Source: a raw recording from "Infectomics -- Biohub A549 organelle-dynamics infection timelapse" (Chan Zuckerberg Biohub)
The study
Live A549 human lung adenocarcinoma cells are filmed on Mantis, a combined label-free and light-sheet fluorescence microscope, in three conditions: uninfected, dengue virus (MOI 5) and Zika virus (MOI 5), with 81 fields each. The collection records cell and organelle dynamics with and without infection.

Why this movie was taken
It is one field of the uninfected control, well B2 (no virus or vehicle added), for comparison with the infected wells. Left: fluorescence, green = CAAX-mScarlet (plasma membrane), magenta = H2B-IFP (nucleus). Right: label-free phase of the same field, one plane. No channel reports infection. There are 11 frames, 120 min apart, from 5 h to 25 h after the other wells were infected (taking the archive's hours post perturbation as the first frame); 0.260 µm per pixel. Fluorescence is a projection that may not span the full cell depth, reduced in size, gamma 0.7, fixed contrast; the brightest parts can saturate. Bleaching, drift and focus are uncorrected. Events shorter than 2 h can be missed. Fields of a well may overlap, so they are not independent replicates. The field was not chosen for its content and may be uneventful.

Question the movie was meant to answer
How do the shape, arrangement, number and nuclei of uninfected cells behave over these 20 h, as a baseline for the infected wells?

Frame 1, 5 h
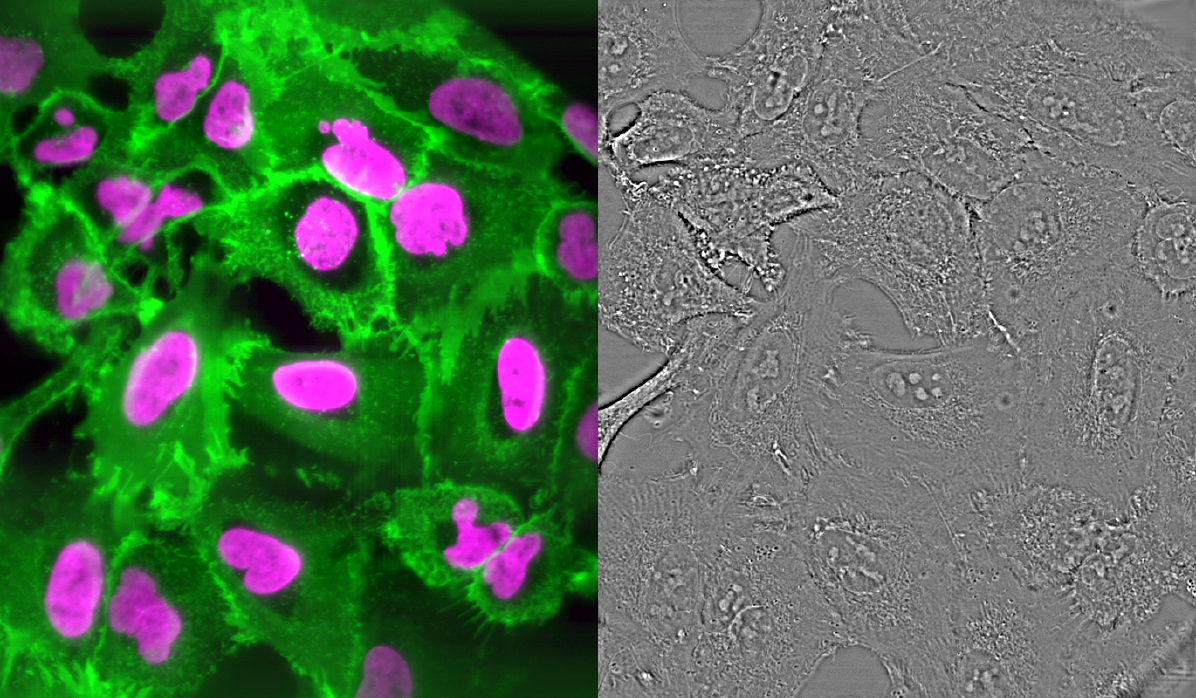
These are A549 cells, an epithelial line from a human lung adenocarcinoma, growing as an adherent sheet. Each cell spreads by actin-driven protrusion, grips the substrate and neighbours, and roughly once a day rounds up and divides. CAAX-mScarlet carries a lipid anchor that holds it mainly in the plasma membrane, so it reports edges, folds and protrusions; H2B-IFP is built into nucleosomes and reports chromatin. Phase adds nucleoli, granules and fibres without a label. With no virus present, the field shows how far shape, number and nuclei change on their own.

The sheet is now in interphase and not quite closed. Most cells are flat and broadly spread, with cell-free gaps between them, and no cell is rounded with condensed chromosomes. Membrane is rich in short spikes and ruffles at borders and free edges, and thin strands bridge one gap, probably retraction fibres or remaining adhesions. Many nuclei are smooth ovals with clear nucleoli, but several are lobed, and one carries a cluster of small buds, perhaps micronuclei. Chromosome missegregation, common in aneuploid cancer lines, could explain these, though overlapping cells can mimic lobes in projection. Irregular nuclei therefore belong to the baseline and cannot by themselves indicate infection.

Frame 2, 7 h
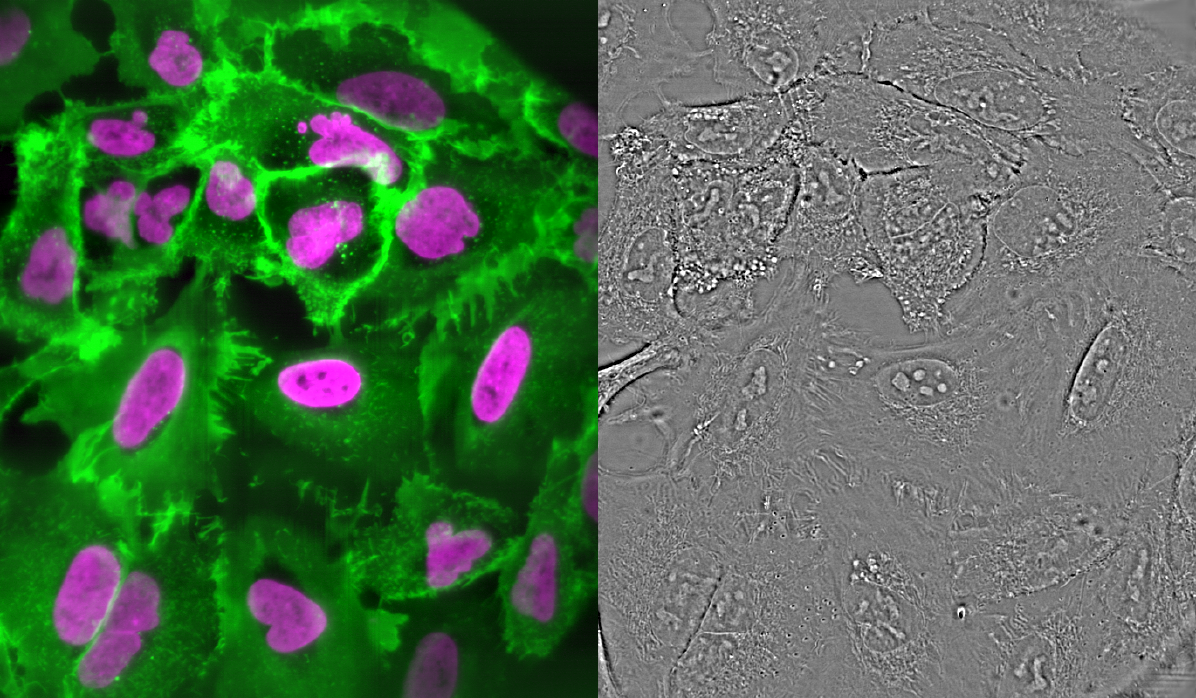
Cells reshaped and shifted within the sheet, while no rounded mitotic or dying cell is visible. In the upper cluster, neighbours packed into polygons with straighter, stronger CAAX borders, and the strand-crossed opening beneath them largely filled; junctional tension and protrusion probably drove this. The cell beside the central gap drew in its broad skirt, leaving a spiky tip.

Its nucleus changed from round and granular to deeply cleft, with CAAX puncta nearby. Contraction or perinuclear membranes may have indented it. A division that failed to separate the chromatin, falling between frames, is also possible.

At lower right, two close, lobed nuclei divided by a membrane line now sit well apart in what look like separate cells, one smoother. They may be recent sisters spreading apart, though their division was not seen. The budded nucleus keeps its buds while its body deforms, arguing against rapid apoptotic breakup. Nucleoli emerging in the central oval nucleus probably reflect reduced H2B saturation.

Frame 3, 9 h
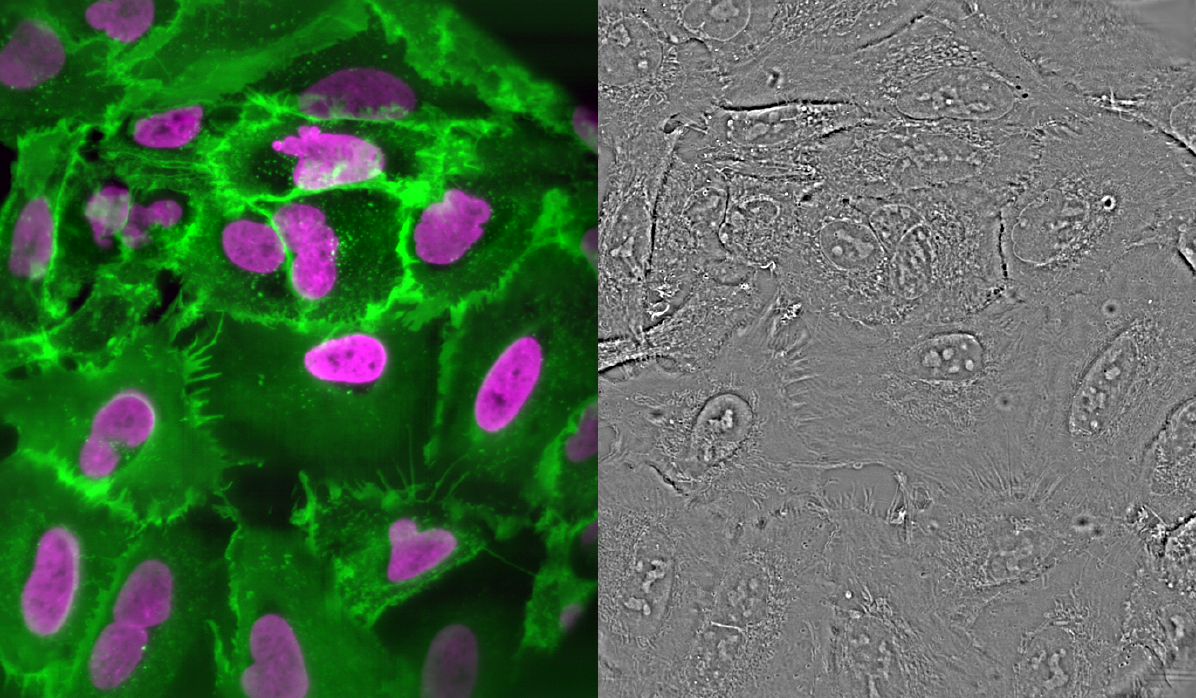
The sheet is closing gaps by cell spreading and rearrangement rather than by visible division: no cell is rounded or has condensed chromosomes. The spiky cell above the central gap has respread, and a broad front spanning it and its left neighbour now covers the opening. The cell with the central oval nucleus shifted toward that front, its nucleus moving about 9 µm, and a second gap has opened along its opposite side. It probably exposed that substrate as its trailing edge followed. A smooth oval nucleus now lies against the cleft one across a CAAX border, so its cell probably moved in. The cleft nucleus has lengthened into one lobed body instead of splitting, which favours mechanical deformation over failed division.

At lower right, the presumed sisters have pulled farther apart, joined now by one long, thin CAAX tether, either a retraction fibre or a remnant of their division bridge. In the upper left, a flat lamella fills another gap, while thick borders loosen and small holes open, with strands across the cluster. Adhesions there are probably turning over as cells pull on each other.

The oval nucleus below this cluster became two-lobed while its cell stayed spread with a spiky edge, making mitosis unlikely; squeezing or overlap could explain it. The multi-budded nucleus persists, so such defects are tolerated for hours without virus.

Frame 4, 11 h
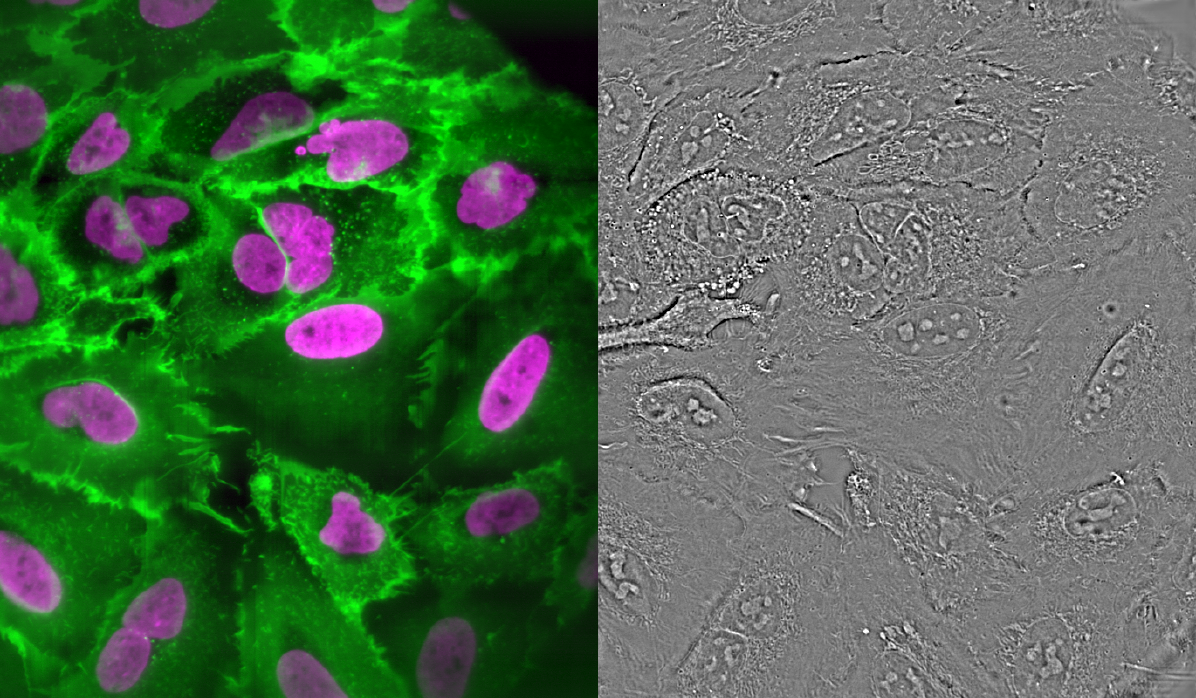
The sheet is still rearranging by crawling and pulling, and again no cell has condensed chromosomes. The cell with the lobed nucleus crawls into the newer gap below the central cell, its nucleus moving about 18 µm in two hours, so only a narrow remnant of that gap is left. At lower right, a cell with an oval nucleus now occupies former dark space beside it. In the upper left the opposite occurs: a cell draws in, with granules crowding its rim in phase, and CAAX-edged holes remain beneath it. Its nucleus, apparently in pieces before, now shows two broad lobes with clear nucleoli, arguing against apoptosis or mitosis.

Nuclei conform to their surroundings. The cleft nucleus widens with more lobes and flattens against the CAAX border it shares with its oval neighbour, while the nucleus above slides past the budded one and tapers along a border. The two-lobed nucleus at left becomes kidney-shaped, supporting reversible deformation.

One bud of the budded nucleus now looks detached, probably as a micronucleus, though a faint chromatin bridge could remain. Its parent nucleus stays intact, so budding can persist here without virus and without breakup of the nucleus.

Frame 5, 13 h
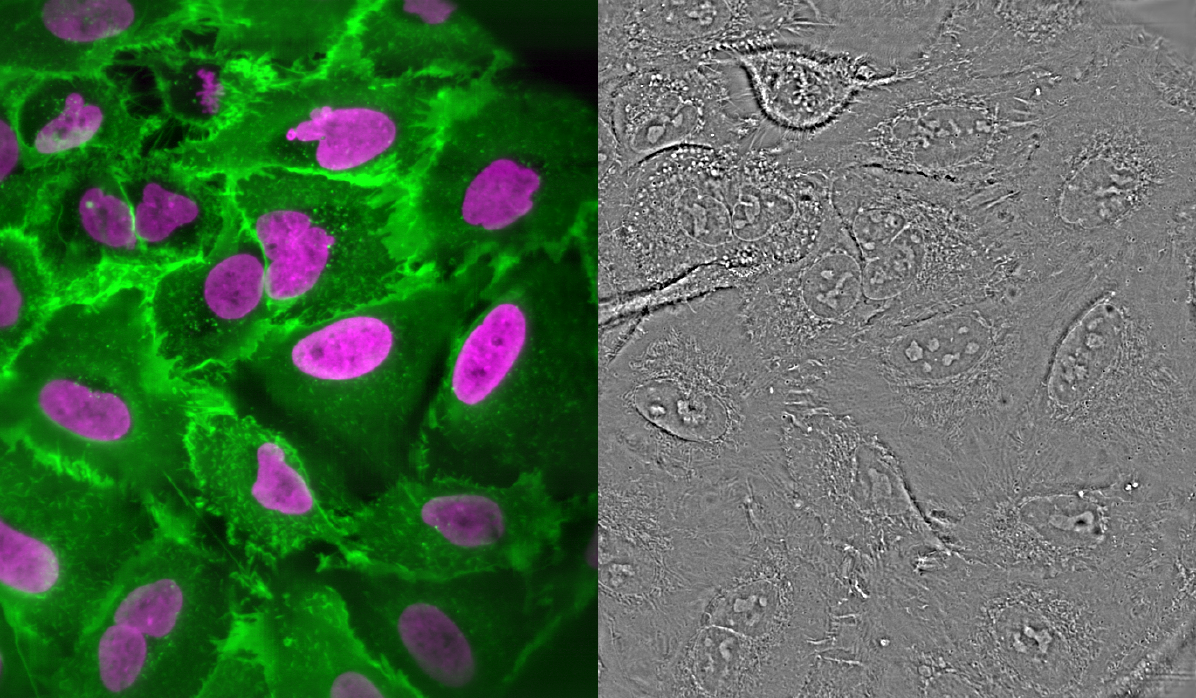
A cell in the upper cluster has entered mitosis, the first clear division stage in this field. H2B has condensed into a narrow, ragged bar, probably a late-prometaphase or metaphase plate seen edge-on, while phase shows a rounded body tethered at both ends. It is most likely the cell whose tapered nucleus lay beside the budded one, since that nucleus is gone. Rounding probably opened the new gap beside it, crossed by CAAX strands that look like retraction fibres.

Elsewhere, the cell with the lobed nucleus crawled on into the remaining gap below the central cell, its nucleus advancing about 22 µm, and largely filled it. The kidney-shaped nucleus at left is a smooth oval again, so its deformation was reversible.

In the upper left, the two broad lobes now look like two nuclei with a CAAX line between them, so a binucleate cell or two tightly pressed cells fits better than one nucleus. The bud that looked detached now touches its parent's buds again, so a free micronucleus is unproven.

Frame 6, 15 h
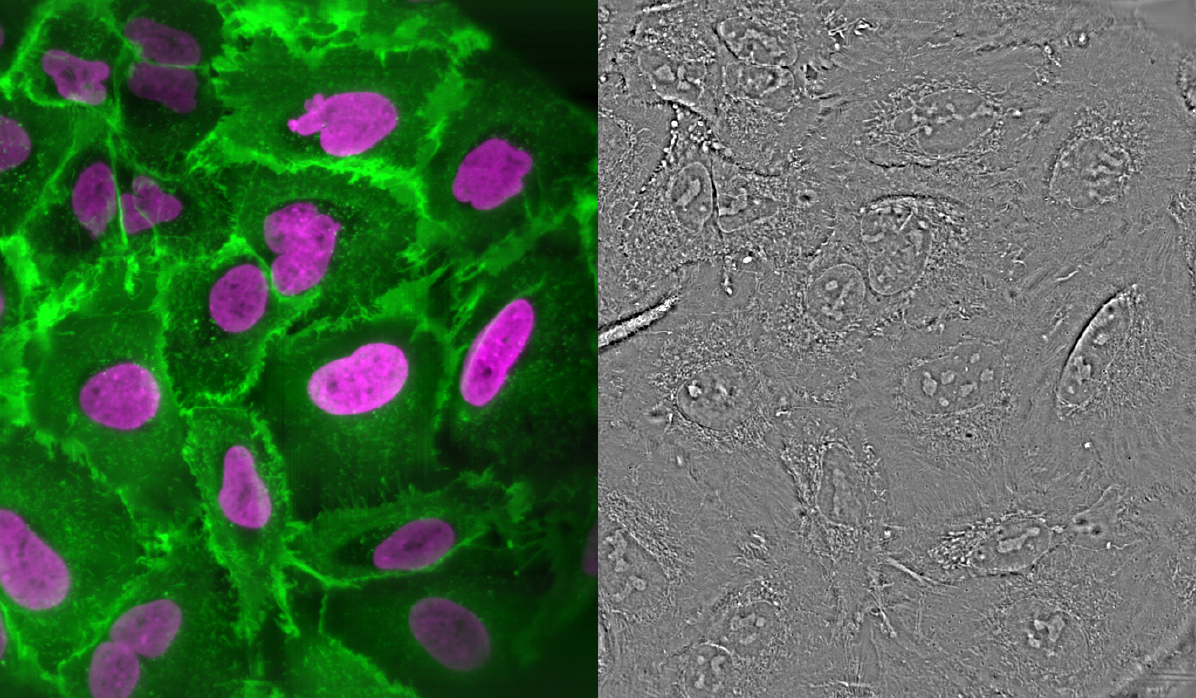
The mitotic cell in the upper cluster has apparently divided and its daughters have respread. The condensed plate is gone, and two dim nuclei lie close together in its place, with nucleoli visible in phase. Anaphase, cytokinesis and nuclear reassembly therefore fit within two hours, though none was caught. The plate's orientation predicted side-by-side daughters, but these nuclei are stacked, so the spindle or daughters probably rotated. Their flattening, with neighbours moving in, closed the gap left by rounding.

Below them, the paired nuclei now flank a long, straight CAAX border with a matching phase line, favouring two tightly pressed cells over the binucleate option. One of these nuclei has become more folded, crossed by a fine membrane strand.

The lobed-nucleus cell that filled the gap below the central cell narrowed and its nucleus smoothed, while its lower-right neighbour drew into a granule-rich spindle. The budded nucleus keeps its attached buds. Division and nuclear irregularity thus coexist in this uninfected sheet.

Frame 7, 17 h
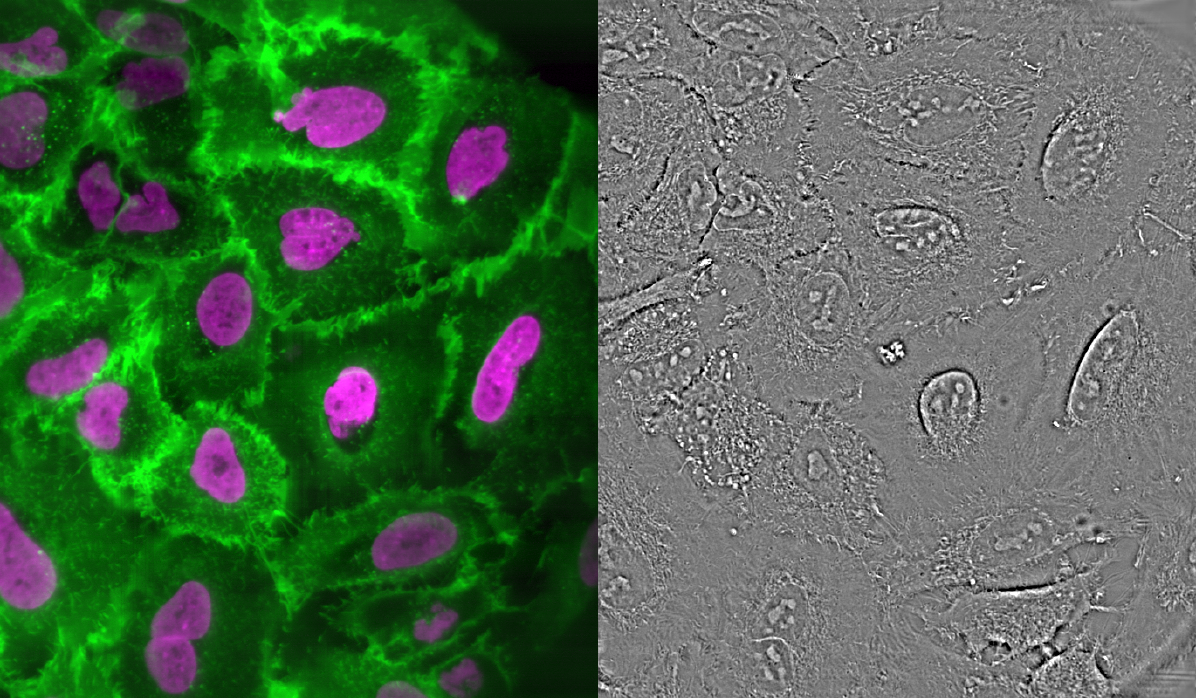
Proliferation has picked up: two more cells have probably divided since 15 h, again between frames. At left, the cell with the smooth oval nucleus, once kidney-shaped, is replaced by two smaller nuclei flanking a strong CAAX border, with granule-rich cytoplasm in phase. A neighbour crawling in could mimic this, but the loss of the large nucleus favours sisters. At lower right, another large oval nucleus gives way to two small, dim, irregular ones within thick, granular, sharply edged bodies that look like daughters not yet fully respread.

The bright nucleus in the centre has shrunk to a compact form with a strong phase rim while its cell stays spread. Nucleoli persist, so it is not in metaphase; contraction, early prophase or early damage are all possible, and its dim lower end may lie partly outside the projected depth.

The cleft nucleus has shortened into a heart shape with converging grooves, probably envelope folds from compression, further supporting mechanical deformation.

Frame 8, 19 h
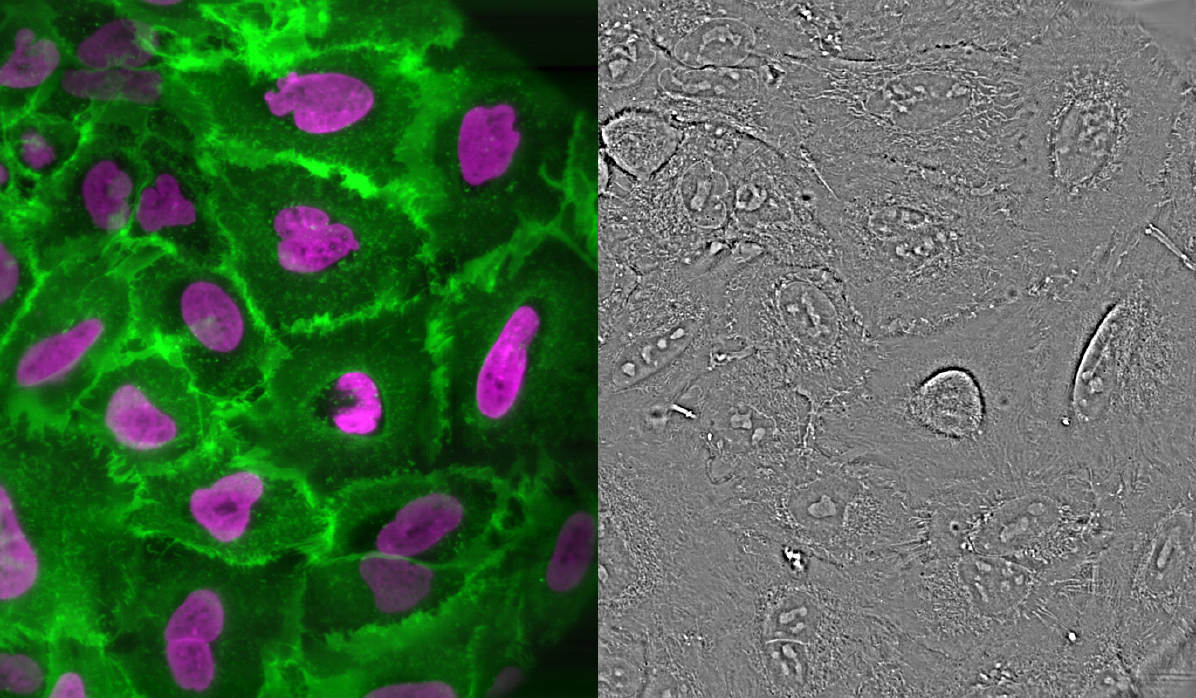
The sheet is absorbing its new daughters while another cell probably divides. At left, the two presumed sisters have flattened and moved apart: their thick shared border has given way to thin junctions, their granules have dispersed and one nucleus has elongated. At lower right, one small dim nucleus appears to have become a larger one in a spread cell beside its oval neighbour, as expected for chromatin decondensing after mitosis. Both changes support the divisions inferred at 17 h.

Near the left edge, a large nucleus is replaced by a small, ragged one in a rounded, sharply edged body, with a second chromatin piece at the frame edge. A recent division fits best, though a dying cell cannot be excluded.

The bright central nucleus is now a crescent around an H2B-poor hollow containing CAAX puncta, and its nucleoli are no longer clear in phase. Its cell remains spread, so deep indentation by perinuclear membranes or early damage competes with prophase or prometaphase.

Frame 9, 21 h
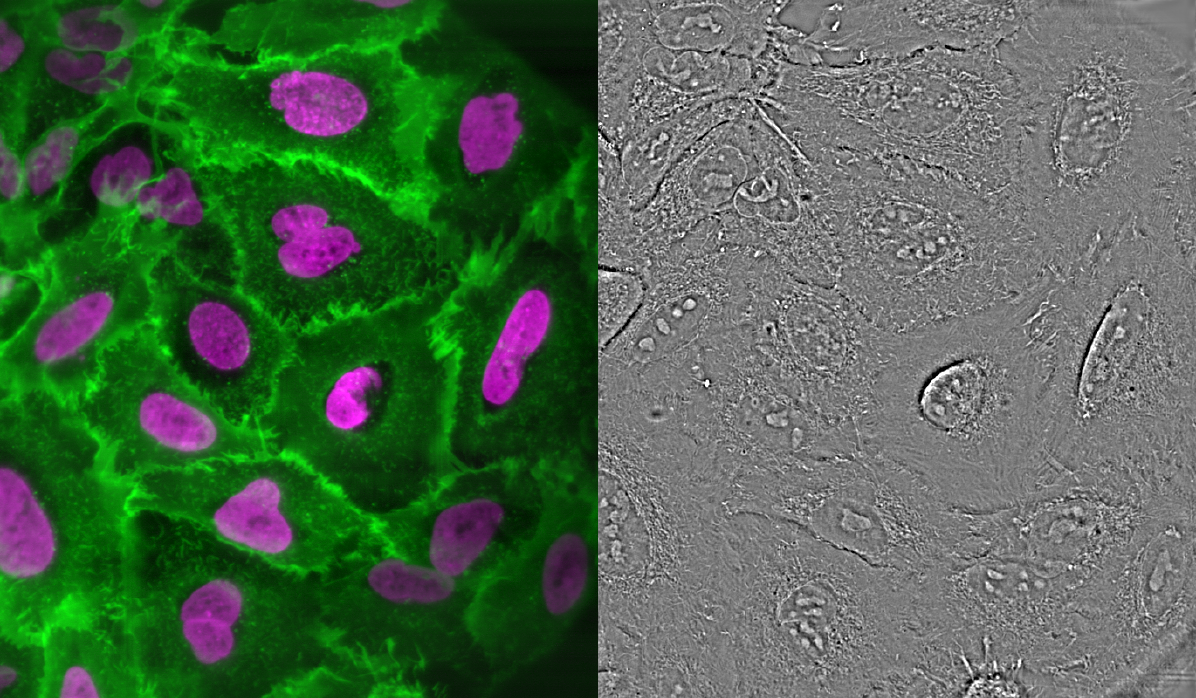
The newest daughters are re-entering interphase, while the central nucleus turns out not to be dividing. Near the left edge, the small ragged nucleus and its companion at the frame edge have been replaced by two smooth, dim, elongated nuclei, with nucleoli and flattened cytoplasm in phase. This supports division and makes the dying-cell alternative from 19 h unlikely.

The central nucleus shows clear nucleoli again, and its hollow has moved to the opposite side, where granules crowd in phase. Prophase or prometaphase no longer fits; reversible indentation, probably by perinuclear organelles or filaments with nuclear rotation or a shift of the indenting mass, fits better.

Two other nuclei may be preparing to divide. H2B has turned grainier in the budded nucleus, now with its buds drawn in close, and in the smooth oval left of centre, whose nucleoli have blurred in phase. Late G2 or early prophase could explain this.

The lower left-hand sister's nucleus has smoothed into an oval, while the lower-right pair slides apart until their nuclei barely touch.

At the bottom edge, a dark body with radiating spikes appears where a nucleus lay, and a sharply edged body has risen at the left edge, close to where a cut-off nucleus lay before. Both may be rounding for mitosis, but the frame cuts off their chromatin.

